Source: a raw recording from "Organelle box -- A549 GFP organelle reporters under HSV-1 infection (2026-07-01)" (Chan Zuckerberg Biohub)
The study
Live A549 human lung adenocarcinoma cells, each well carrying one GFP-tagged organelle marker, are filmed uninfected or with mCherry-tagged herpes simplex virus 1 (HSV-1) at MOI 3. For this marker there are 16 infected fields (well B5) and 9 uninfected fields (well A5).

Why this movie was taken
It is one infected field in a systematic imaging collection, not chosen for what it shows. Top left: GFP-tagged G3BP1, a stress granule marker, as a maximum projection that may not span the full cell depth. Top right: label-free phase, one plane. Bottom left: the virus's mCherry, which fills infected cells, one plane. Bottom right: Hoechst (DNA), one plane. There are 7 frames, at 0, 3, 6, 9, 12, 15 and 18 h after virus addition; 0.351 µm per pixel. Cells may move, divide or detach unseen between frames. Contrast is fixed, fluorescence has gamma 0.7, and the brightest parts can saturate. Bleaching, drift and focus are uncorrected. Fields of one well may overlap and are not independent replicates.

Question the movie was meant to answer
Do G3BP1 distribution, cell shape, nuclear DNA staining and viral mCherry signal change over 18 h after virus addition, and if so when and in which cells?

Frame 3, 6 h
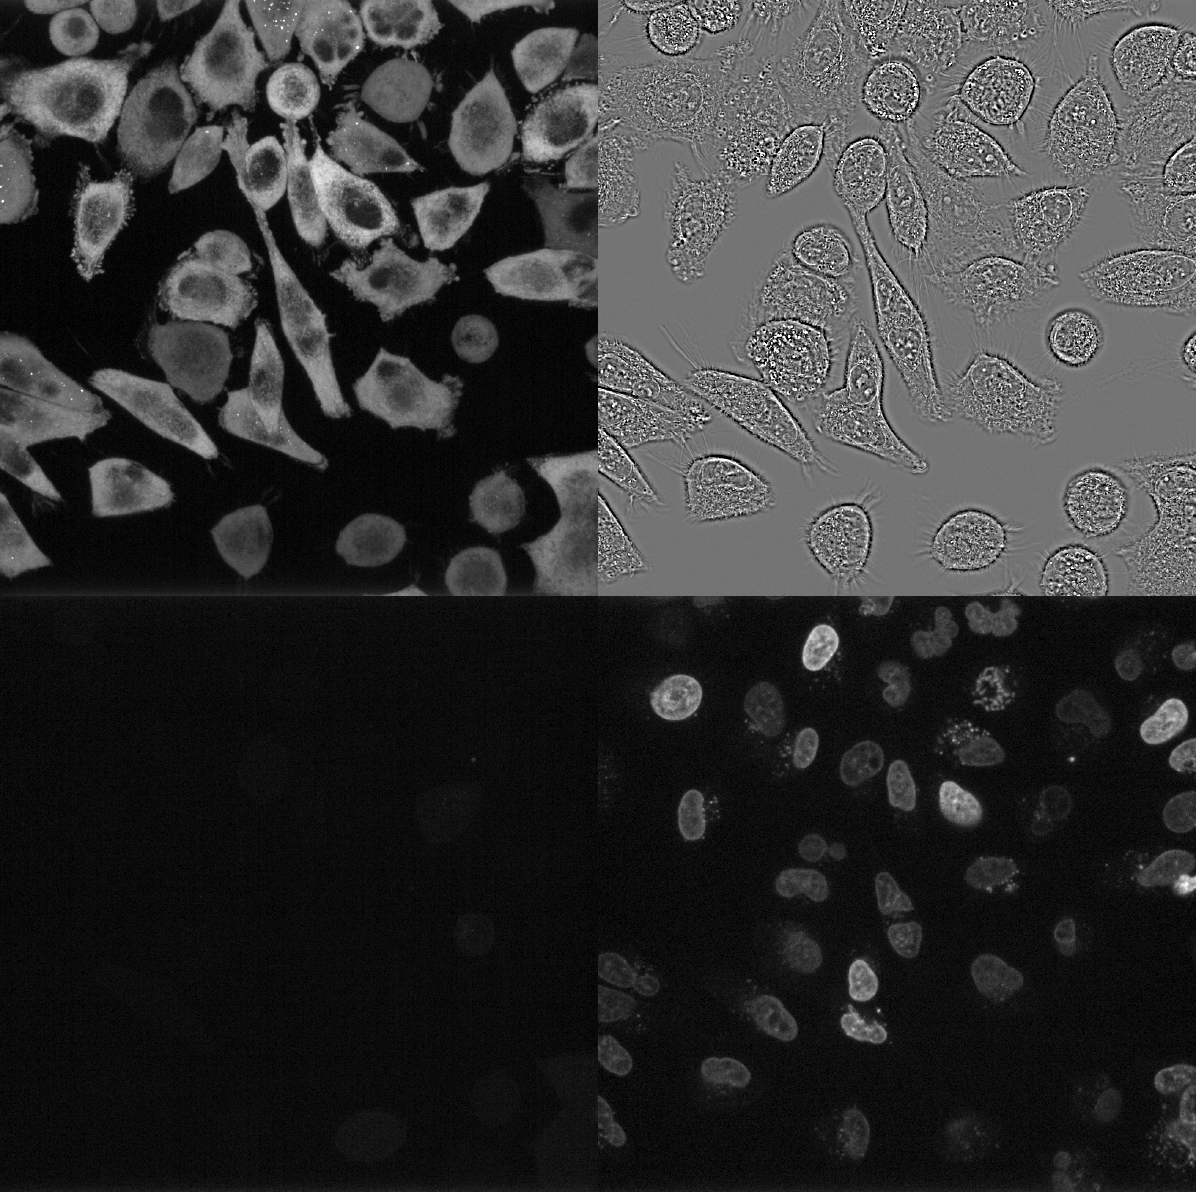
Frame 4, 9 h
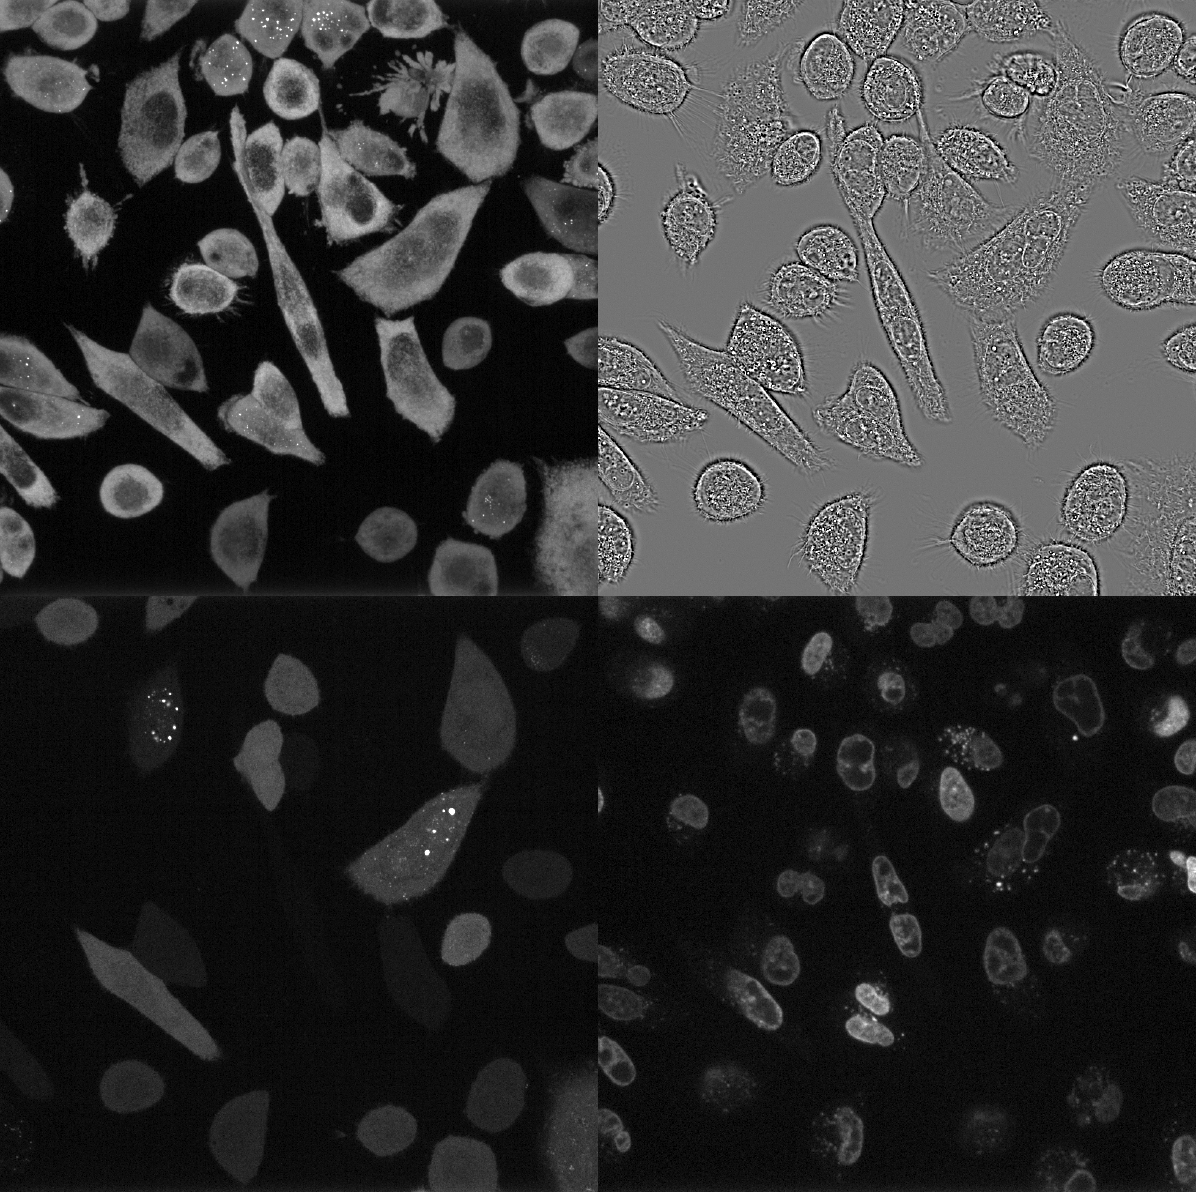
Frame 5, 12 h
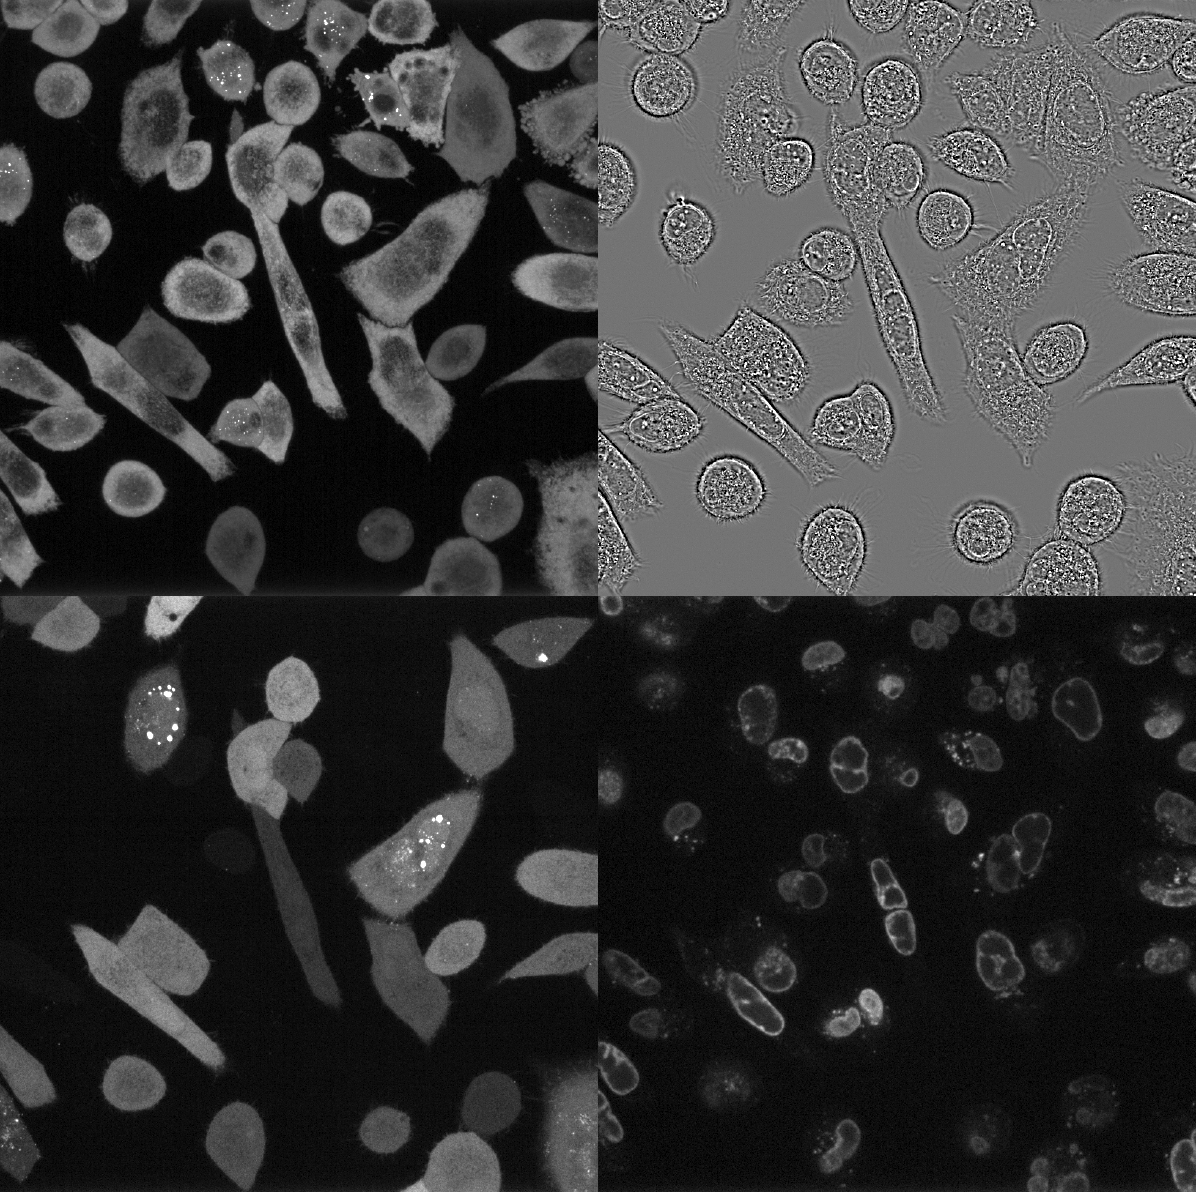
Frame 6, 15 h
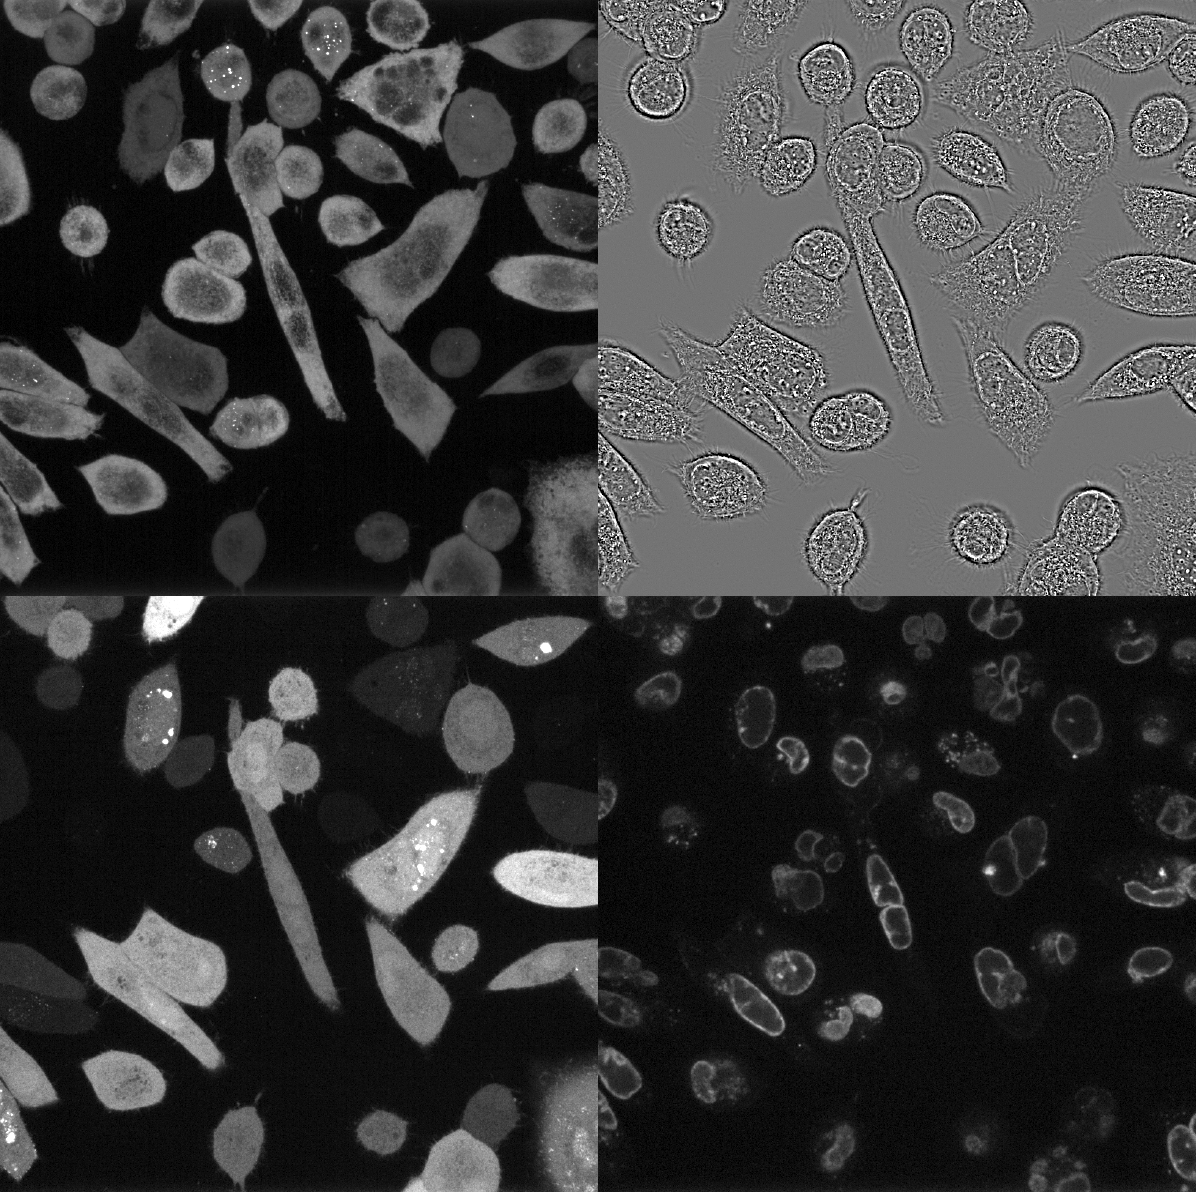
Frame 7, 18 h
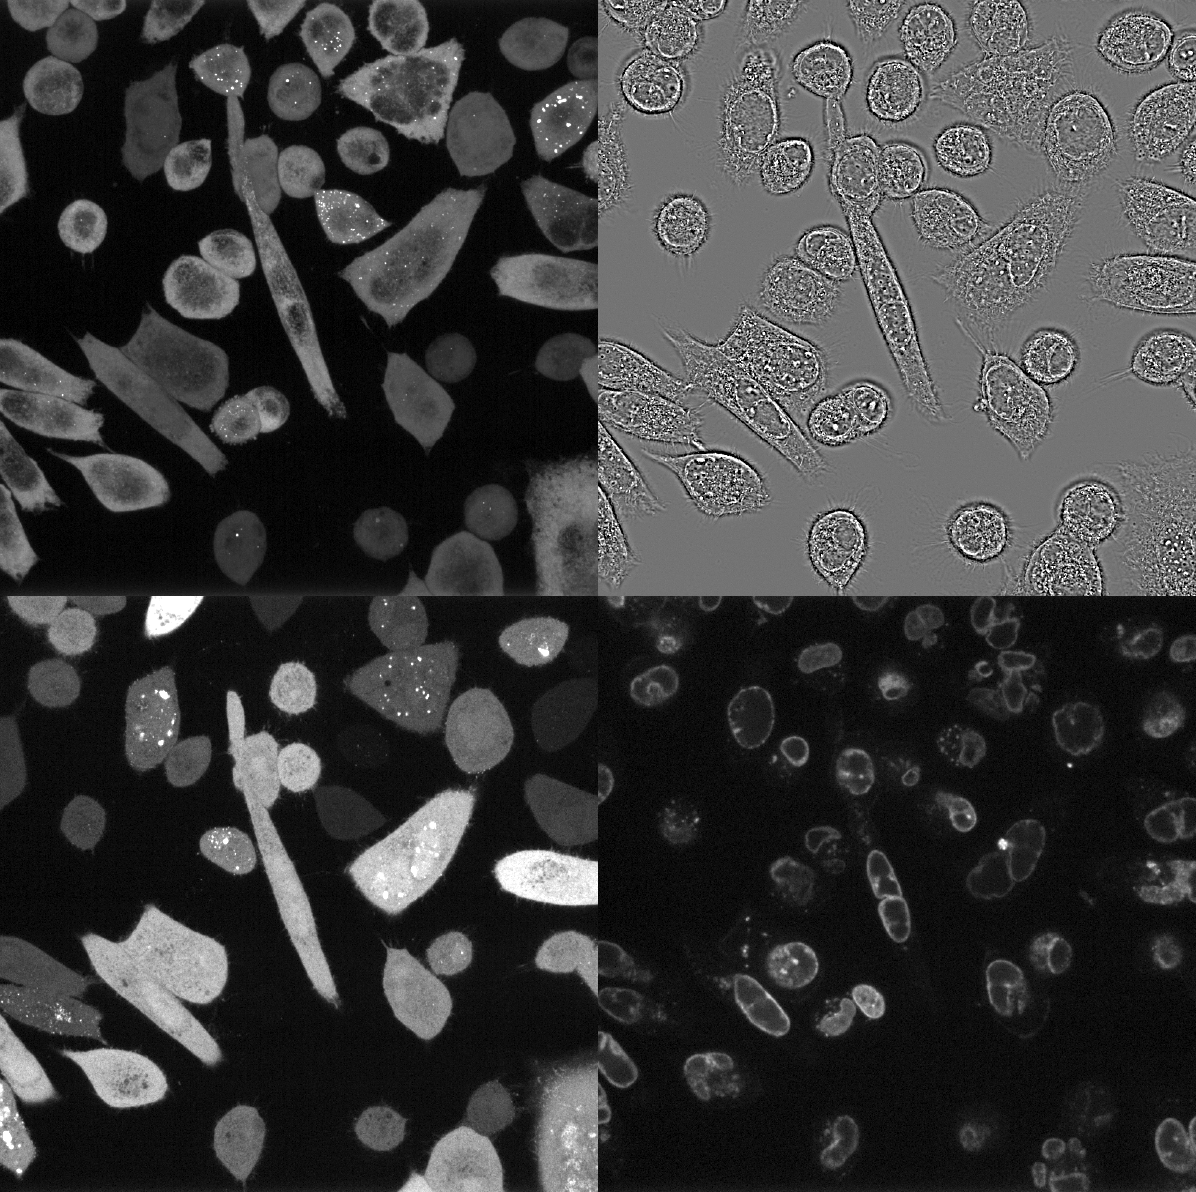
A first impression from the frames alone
Bright mCherry foci mark a subset of infected cells and do not track the amount of diffuse mCherry. Frames: at 9 h the upper-left cell already has sharp foci while its diffuse mCherry is weak, and the multinucleated top cell shows specks at 15 h when barely positive. The two lower-left cells and the brightest right-edge cell stay largely free of large foci despite much stronger diffuse signal. Foci persist and enlarge over 3-9 h, many along the nuclear DNA rim. Inference: concentration-driven aggregation alone would put foci in the brightest cells first, so the foci may report a cell state, such as a replication-stage assembly, a defective infection, a nuclear quality-control body, or a site that recruits the reporter. The background describes mCherry only as filling infected cells.

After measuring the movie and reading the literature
Some herpes-infected nuclei carry bright red clumps
In four filmed fields from one well of cells given a red-tagged herpes virus, about a third of red nuclei (50 of 144) showed bright red clumps at 18 hours, and equally red nuclei could have them or not; what the clumps are could not be tested.

HSV-1 assembles capsids in the nucleus, so reporter clumps there could mean assembly, clumping of a tagged protein or a cell response. Three tests would decide: the construct, mCherry z-stacks, and capsid, ICP8, PML and chaperone staining. None can be run here; the record says only that mCherry fills cells. Cause and composition are therefore untested.

What is seen is firm but limited to four infected fields of one well and one uninfected field. Foci occur in 0/314 uninfected nuclear measurements and 0/306 at 0-3 h, appear in all four infected fields at 9 h, and mark 50/144 mCherry-positive nuclei at 18 h.

The boldest claim I keep is narrow: reporter amount alone does not decide which nuclei have foci. At 18 h, within diffuse 50-300, 24 nuclei had at least two and 28 had none, with the same median diffuse signal, 184. I do not claim independence. Large foci were absent from the dimmest nuclei at 15 and 18 h (0/20, 0/11), and focus signal rose with diffuse at 9 h. A fall at high diffuse is clear only at 18 h (16/37 at 150-300, 13/32 at 300-500, 4/26 at 500-700). Chance nucleation of a concentration-dependent condensate remains possible.

Image handling cannot easily make foci that controls lack, but it can hide them. mCherry is one plane, not a projection; small test spots vanish in bright cells, saturation prevents a test above 700, and resizing and gamma affect measured area. Foci grew in the upper-left cell but measured area fell in the binucleate cell after 12 h, and no general rim preference exists.

The favoured inference, at about even odds, is mCherry at least partly on a structural protein such as VP26, gathering or aggregating in some nuclei. Edge puncta followed in one cell fit labelled particles. Smooth bright cells do not fit a pure capsid fusion. Evidence for a replication-stage link is mixed: larger nuclei at 12 and 18 h but not 15 h; rim-shifted DNA at 18 h only. Mixed stock, quality-control bodies and overlying lysosomes remain rivals.

The nearest paper opened, PMC3432071, shows nuclear aggregates of fluorescent VP26 in a growing fraction of HSV-1-infected cells, separate from replication compartments and PML bodies. What is left as new is only the live per-cell comparison with a diffuse pool in A549 cells. This is probably a tagged-protein effect of modest interest.

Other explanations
1. Mixed stock or coinfection, some genomes giving a structural fusion and others free mCherry (about 15%). For: both outcomes at equal diffuse (24 v 28 nuclei at 18 h); 63/77 keep foci. Against: 26 gains and 14 losses; no genotype. Can coexist with the main account.
2. Free or foreign mCherry caught in nuclear quality-control (VICE-like) sites (about 12%). For: VICE domains take in misfolded protein. Against: edge puncta unexplained; not stained.
3. Concentration-dependent condensation with chance nucleation (about 12%). For: no large foci in the dimmest bin at 15-18 h, positive correlation at 9 h, variable outcome at one level. Against: 4/26 at 500-700 at 18 h; foci at diffuse 47 in the upper-left cell. A strict all-cells threshold is contradicted; chance nucleation is not excluded.
4. Lysosomal or cytoplasmic mCherry overlying the nucleus (about 9%). For: one plane, registration with Hoechst unverified. Against: upper-left foci follow the inner side of the Hoechst ring.
5. Optical or display artefact for presence of foci (about 2%): contradicted by 0/314 and 0/306. Absence is different: saturation, sensitivity and the single plane can all hide foci. mCherry is not projected or averaged over depth, but resizing, gamma and fixed contrast can blur and clip spots and inflate focus area.

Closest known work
Nearest: PMC3432071 (opened), HSV-1 with fluorescent VP26. Same: bright nuclear aggregates in a fraction of infected cells (25% of nuclei at 6 h, 70% at 10 h for one GFP-VP26 strain), distinct from ICP8 compartments and PML bodies, many lacking capsids; varies with tag and cell type. Differs: known fusion, mainly fixed Vero/RPE cells. Left as new: per-cell live comparison of foci with a diffuse pool in A549, with reporter unknown. Its Figure 4 caption describes the closest plot.
PMC3116869 (opened): pseudorabies VP26-mRFP is punctate in nuclei, then cytoplasm, while another virus' free reporter fills cells; neurons.
PMC5977239 (opened): HSV-2 VP26-mNeonGreen, nuclear, cytoplasmic and membrane puncta without aggregates; notes aggregation in earlier constructs.
PMC2752995 (opened): VICE domains collect misfolded protein; not a viral reporter.
PMC5671993 (opened) and PMC6570482 (opened): cell-to-cell variation in HSV-1 onset and ICP4 foci.
PMC7948757 (opened): VP26-eYFP/gM-mCherry time-lapse; no matching foci in passages read.
PMC12204162 (not opened, abstract): HSV-1 nuclear aggregates of host factors.

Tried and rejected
- Low spot threshold: false positives in mCherry-negative nuclei; even 30 units gave 8/306 at 0-3 h in infected fields. 60 units used.
- Simple correlation: at 18 h absolute count rises with diffuse (Spearman 0.32), relative count falls (-0.21); sign depends on threshold, so injected spots and matched bins used.
- General rim placement: not supported.
- Time since onset as sole cause: not excluded. Of 27 nuclei with onset at 9 h, 11 ever had foci and 16 did not; diffuse 98 v 102 at 9 h, 333 v 523 at 18 h, confounded by lost sensitivity and linking errors.
- Stage markers: size differed at 2 of 3 times, Hoechst rim shift at 1 of 3; mean Hoechst never; cytoplasmic G3BP1 only at 15 h (219 v 177, p=0.018).
- G3BP1 granule origin: no general match by eye, not measured.
- A check crashed; corrected in a check.

